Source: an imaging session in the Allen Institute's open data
# A motor cortex neuron earns water in spells while two neighbours strengthen their bursts

For 27 minutes, one neuron in a mouse's motor cortex controlled the animal's access to water. It was an awkward cell for the job. It stayed active for long stretches and then went quiet for up to 101 seconds, and it had quiet spells outside the task too. Success and failure came in streaks that followed these spells.

Late in the session the mouse won 28 of 30 trials. The controlling neuron was more active then, but between trials as well as during them. Its brief response to the start of a trial was there early on and changed little. In two of its neighbours, neither of which controlled the reward, the burst at the start of a trial more than tripled.

## The circuit and the task

Layer 2/3 of primary motor cortex contains excitatory neurons that combine input from sensory cortex, the thalamus and one another, and pass the result to the deeper cells that command movement. A brain-computer interface lets an experimenter choose one of them, the conditioned neuron, and make reward depend on it alone. Other work with this task chose active cells with weak responses to the start of a trial. Mice improved within tens of trials, and the conditioned neuron usually gained more activity than most cells around it (Daie and colleagues, 2026, bioRxiv preprint).

Here, an eight-month-old female mouse expressed the calcium indicator jGCaMP8s in excitatory neurons. Twenty-six cells picked by the experimenter were imaged 125 micrometres deep, about 19 times a second. Activity is given as percent above each cell's resting brightness, and changes as points on that scale. It is an indirect measure of firing.

Each trial began with a water port withdrawing and a tone sounding. While the conditioned neuron was above a threshold, the port stepped towards the mouth. If it covered 6 millimetres within ten seconds, a lick released water. The next trial could not begin until the neuron had stayed below threshold for half a second. The threshold was adjusted several times along the way.

Every trial also ended with a period programmed for blue light, typically 2.5 seconds long. The records name no light-sensitive protein and do not say where the light fell. The same cells were imaged without the task for three minutes beforehand and again four hours afterwards, when light may also have been given. All measurements below come from this one session in one mouse.

## The conditioned neuron has long active and quiet spells

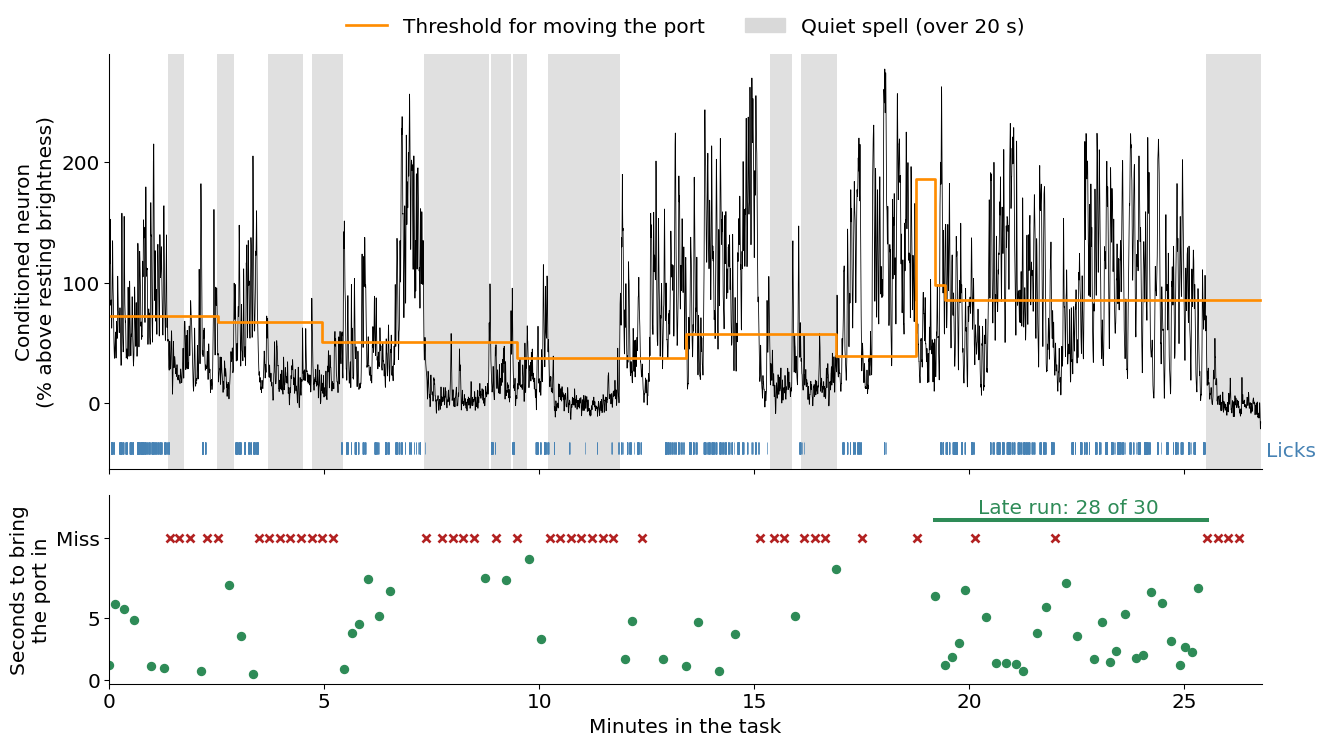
The mouse earned water on 57 of 99 completed trials. A success was followed by another success 75% of the time, while a miss was followed by a success only 32% of the time. Outcomes formed 28 streaks. Shuffling the order of trials gave about 49, or 45 if trials were shuffled only among those with the same threshold.

Underneath the streaks, the conditioned neuron went through eleven quiet spells, defined as more than 20 seconds without rising 60% above rest. They filled a third of the session and wholly contained 29 of the 42 misses. The neuron's fluctuations had a memory of about 18 seconds, against 4.5 seconds for the median cell. Between the tenth and twelfth minutes it missed seven trials in a row, although the threshold was then at its lowest.

The other cells as a group did not shut down at these times. The conditioned neuron averaged 13% in quiet spells and 88% outside them, while the others averaged 25% and 29%. Four neighbours reliably dimmed with it and one brightened. Nor did the cell slip out of focus: the brain's average position differed by less than 0.2 micrometres between the two conditions.

The other 25 cells together predicted only 19% of the variation in the neuron's activity in held-out stretches of the session. Licking, which depended on the neuron bringing the port in, predicted 22%, and brain motion nothing. Away from licking, the neuron still rose and fell with a few neighbours (correlations up to 0.47).

The probable cause is a slowly changing input that reaches some cells and spares others. Mice in other tasks are known to move between minutes-long performance states that track arousal and uninstructed movement (Hulsey and colleagues, 2024, Cell Reports). A held posture would also fit. Neither pupil nor limbs could be examined here, so the source of the input remains a guess.

## Its activity is not confined to the time when it pays

On successful trials the conditioned neuron averaged 88% while it was bringing the port in. In the four seconds after the water arrived it averaged 95%, no lower, although activity then earned nothing.

This persistence had a cost, because the next trial had to wait for the cell to settle. Waiting consumed five minutes of the session, and eleven waits exceeded ten seconds. Two of these, lasting 15 and 56 seconds, came after misses. The neuron had failed to deliver during the trial, then became strongly active once it was over, with no water and few or no licks. Its active state therefore does not require reward.

Altogether, the periods in which the port could move took up 40% of the session but held only 17% of the neuron's time above threshold. The rules exaggerate that mismatch, since activity ends a trial and prolongs a wait. Still, the cell's overall level seemed to be set over tens of seconds, not trial by trial.

## A late run of success looks like learning, and then collapses

Over the first 19 minutes the mouse won 29 of 65 trials, at 1.5 rewards a minute. Over the next six it won 28 of 30, at 4.4 a minute. The port had become harder to move: the threshold began at 72% above rest, was lowered as far as 37%, leapt to 186% for one trial, and stood at 85% for nearly all of this late run. A higher threshold is also easier to fall below, and the average wait after a reward shrank from 5.7 to 2.2 seconds. The image did not brighten: the typical cell's resting brightness fell by about 17% over the session.

The conditioned neuron's average during trials rose from 45% to 93%, though only from 77% to 97% on successful trials. Its activity between trials rose too, from 77% to 108%. During drinking it went from 67% to 119%, with licking unchanged at a little over six licks a second. Few other cells followed. The median change during trials was −1 point, and only two neighbours, gaining 46 and 77, rivalled the conditioned neuron's 48. Counting the time between trials as well, the conditioned neuron gained most, 40 points against 25 for the next cell.

Such sparse change agrees with published work, but the evidence for lasting learning is weak. The neuron had already averaged 95% in the first ten trials, and its activity during trials showed no reliable trend over the session. The run was picked out after the fact, and about 4% of simulated sessions with the same streakiness and no learning contain one as good. In the final 76 seconds the neuron fell silent and the mouse missed its last four completed trials. The most cautious reading is that an active state the cell already had was held for longer.

## Trial starts move the circuit after a reward, but not after a miss

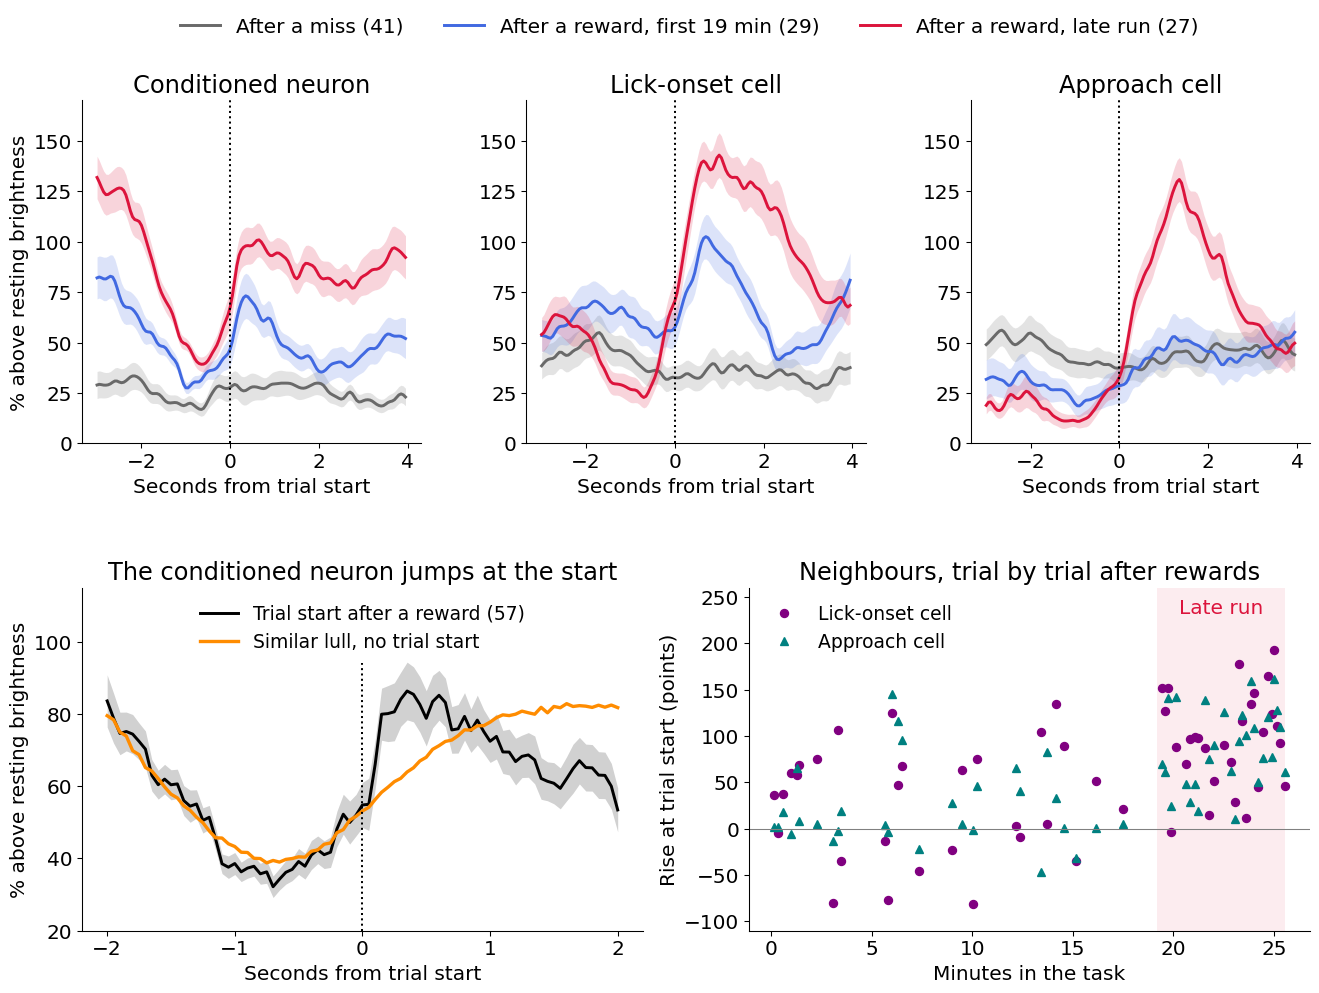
The figure shows the conditioned neuron and the two neighbours that gained most, with shading for standard error. The neighbours are named for their behaviour around reward. The lick-onset cell bursts as licking begins, and the approach cell is active until the port arrives.

When the previous trial had been rewarded, 20 of the 26 cells changed their activity in the first two seconds of the new trial, 15 upwards and 5 downwards. Much of this came from the late run, as only five changed reliably in the first 19 minutes. Eight of the 20 changed by about 15 points or more, and the smaller changes may include light from surrounding fibres. When the previous trial had been a miss, no cell changed reliably. The lick-onset cell rose by 64 points after rewards and fell by 4 after misses. For the approach cell the figures were 55 and 1.

The conditioned neuron responded quickly. Trials could begin only during a lull in that very cell, and lulls tend to end, but similar lulls at other moments ended gradually. At trial starts after a reward it jumped within about 0.2 seconds. Over the first half second it gained 34 points, against 14 after similar lulls, and it rose on 49 of 57 occasions. After misses there was no jump. Such speed suggests a sensory input.

The tone was the same after rewards and misses, so it was not enough to drive these cells. After a reward, however, the port withdrew all the way from the mouth, which the mouse could probably feel. The mouse had also just drunk and was presumably more engaged, whereas 29 of the 41 starts after misses fell in quiet spells. The session cannot separate these influences. Either could prolong a streak, by letting one success set up a vigorous start to the next trial.

## Two neighbours strengthen their bursts abruptly

Counting only trials that followed a reward, the lick-onset cell's rise went from 29 points in the first 19 minutes to 102 in the late run. The approach cell's went from 23 to 89. In the late run they peaked in order, at about 1.1 and 1.5 seconds. Occasional large bursts had occurred earlier, with no upward trend. They became the rule from the beginning of the late run, just after the threshold was raised.

These bursts were not rebounds from a lull. At matched moments without a trial start the two cells rose by only 35 and 6 points. The conditioned neuron's rise over the same two seconds doubled, from 20 to 41 points, but its rebound after similar lulls grew as well, to 46. Its initial jump changed little, from 30 points to 39.

The mouse's behaviour changed alongside. Shortly before late trials, licking had dropped to 0.9 licks a second, from 2.3 before earlier ones. The lick-onset cell then began climbing slightly ahead of the trial, so its burst was not purely a reaction. After the start, the brain shifted by about 0.9 micrometres, against less than 0.1 earlier, which suggests a new body movement.

That shift is unlikely to have produced the bursts optically, because eleven weakly active cells changed by only −1 point on average at the same moment. Allowing for the shift left the approach cell's growth intact, but made the lick-onset cell's uncertain. Both cells' growth remained on trials with no early contact between tongue and port.

A plausible guess is that the mouse developed a routine of drinking, pausing and then moving, and that these two cells belong to that movement. Whether it helped is unclear. In the late run, larger bursts in the lick-onset cell went with larger rises in the conditioned neuron (correlation 0.64), but the two also varied together after misses (0.56). The bursts were not sufficient. In the final silence the approach cell still burst 6.4 times a minute, against 6.6 in the late run, and the lick-onset cell 5.6 times, against 9.3. The conditioned neuron went from 8.4 bursts a minute to none.

## Drinking quiets several cells, and the light period interrupts some

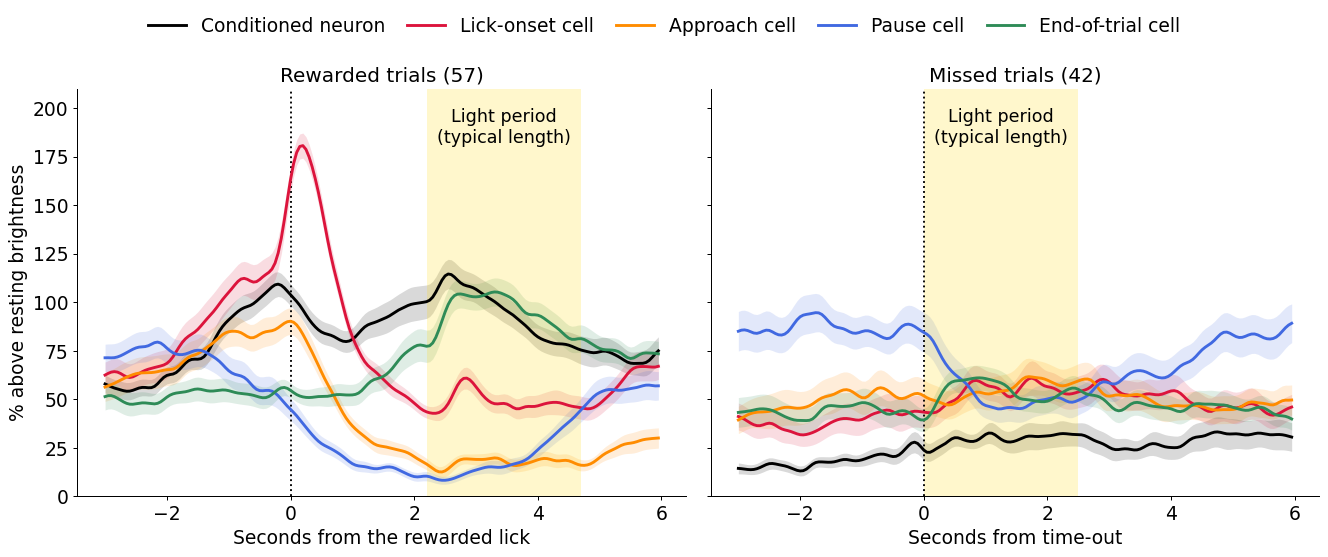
Around each reward the cells passed through a sequence. The approach cell peaked at the first lick. The lick-onset cell peaked 0.2 seconds later, at about 185%, then fell away while the mouse was still licking steadily. It also rose by 50 points at the start of 68 licking bouts that brought no new water, so it marks the beginning of an action more than the reward. The conditioned neuron did not rise at those bouts.

One to two seconds into drinking, 13 of the 26 cells were dimmer than one to three seconds before the reward. Only six fell by more than 10 points, and the smaller drops may reflect surrounding fibres. Two cells were brighter, including the conditioned neuron, which stayed near the level it had reached in bringing the port in. The approach cell fell from 67% to 26%. The deepest drop, from 73% to 13%, belonged to a cell that was active during misses and just before late trials, here called the pause cell. Opposite responses to movement are known in the deeper layers of motor cortex, where some cells gain excitation while others lose the voltage fluctuations that made them fire (Schiemann and colleagues, 2015, Cell Reports). Something similar, or local inhibition, could act here.

The light period began 2.2 seconds after a reward, or immediately at the time-out of a miss. After misses it changed nine cells, five of them weakly active cells that dimmed slightly. The pause cell dropped from 85% to 50%, falling on 33 of 42 occasions. Another neuron, the end-of-trial cell, rose by 16 points after misses and 36 after rewards. Across cells, the first second's responses in the two settings were moderately alike (correlation 0.52), which suggests a common trigger.

The mouse seemed to notice the light, because after rewards its licking abruptly halved, from 5.9 to 2.8 licks a second. Weakly active cells dimmed by about 4 points when the period began after a miss. They brightened by 2 to 3 points when it ended, even if it ended unusually early or late. A visible flash that interrupts the mouse would explain these effects, but that is a guess. They are not evidence that light acted on the neurons directly.

## The partnerships were there before the task and outlasted it

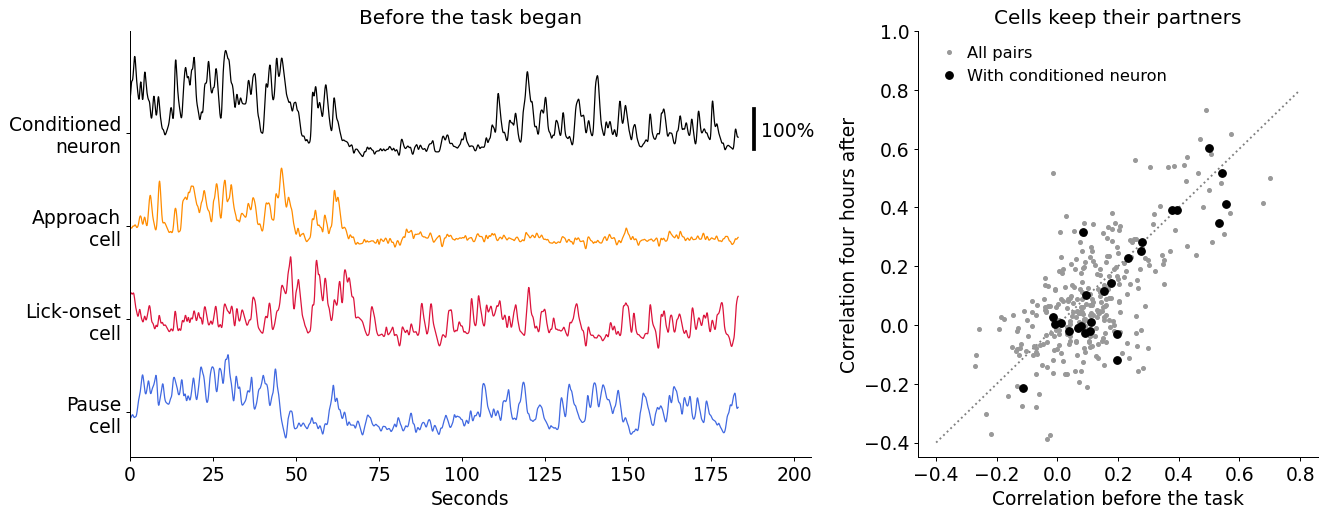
Before the task began, the conditioned neuron was already the most active of the 26 cells relative to its resting level, which may be why it was chosen. It averaged 69%, compared with 61% across the task. It had one quiet spell of 47 seconds, which began as most other cells dimmed too. Four hours later it had seven quiet spells, of 22 to 49 seconds, in 13 minutes. It then averaged 35 to 38%, though of a resting brightness that had doubled. Its slow switching did not need the task, and there was no sign of a lasting increase.

The two neighbours that later gained most were already its partners, although four equally close partners gained nothing. Before the task, with slow drifts set aside, its correlation was 0.54 with the approach cell and 0.38 with the lick-onset cell, where the average pair had 0.12. Four hours afterwards the values were 0.52 and 0.39. Across all 325 pairs, the pattern of correlations before the task resembled the pattern during it (0.63) and afterwards (0.69). Removing the signal shared by weakly active cells did not weaken this resemblance.

The task did temporarily pull some partners apart. The correlation between the conditioned neuron and the approach cell fell to 0.16 during the task and 0.03 in the late run, probably in part because drinking quieted only the approach cell. Stable shared inputs or local connections would explain why the partnership returned. Correlations cannot exclude finer changes in connectivity, which direct stimulation has revealed in this task (Daie and colleagues, 2026).

## What the session suggests

These cells appear to be governed on two time scales. A slow influence decides whether the conditioned neuron is available for tens of seconds at a time. A faster sequence, tied to starting, licking and pausing, runs through it and its neighbours. Reward came most readily when both were strong. With 26 hand-picked cells and no measure of the body, this account is a hypothesis. The firm observation is narrower: during the best run, the neuron that earned the water was more active both in and between trials, while two neighbours gained activity mainly within them.

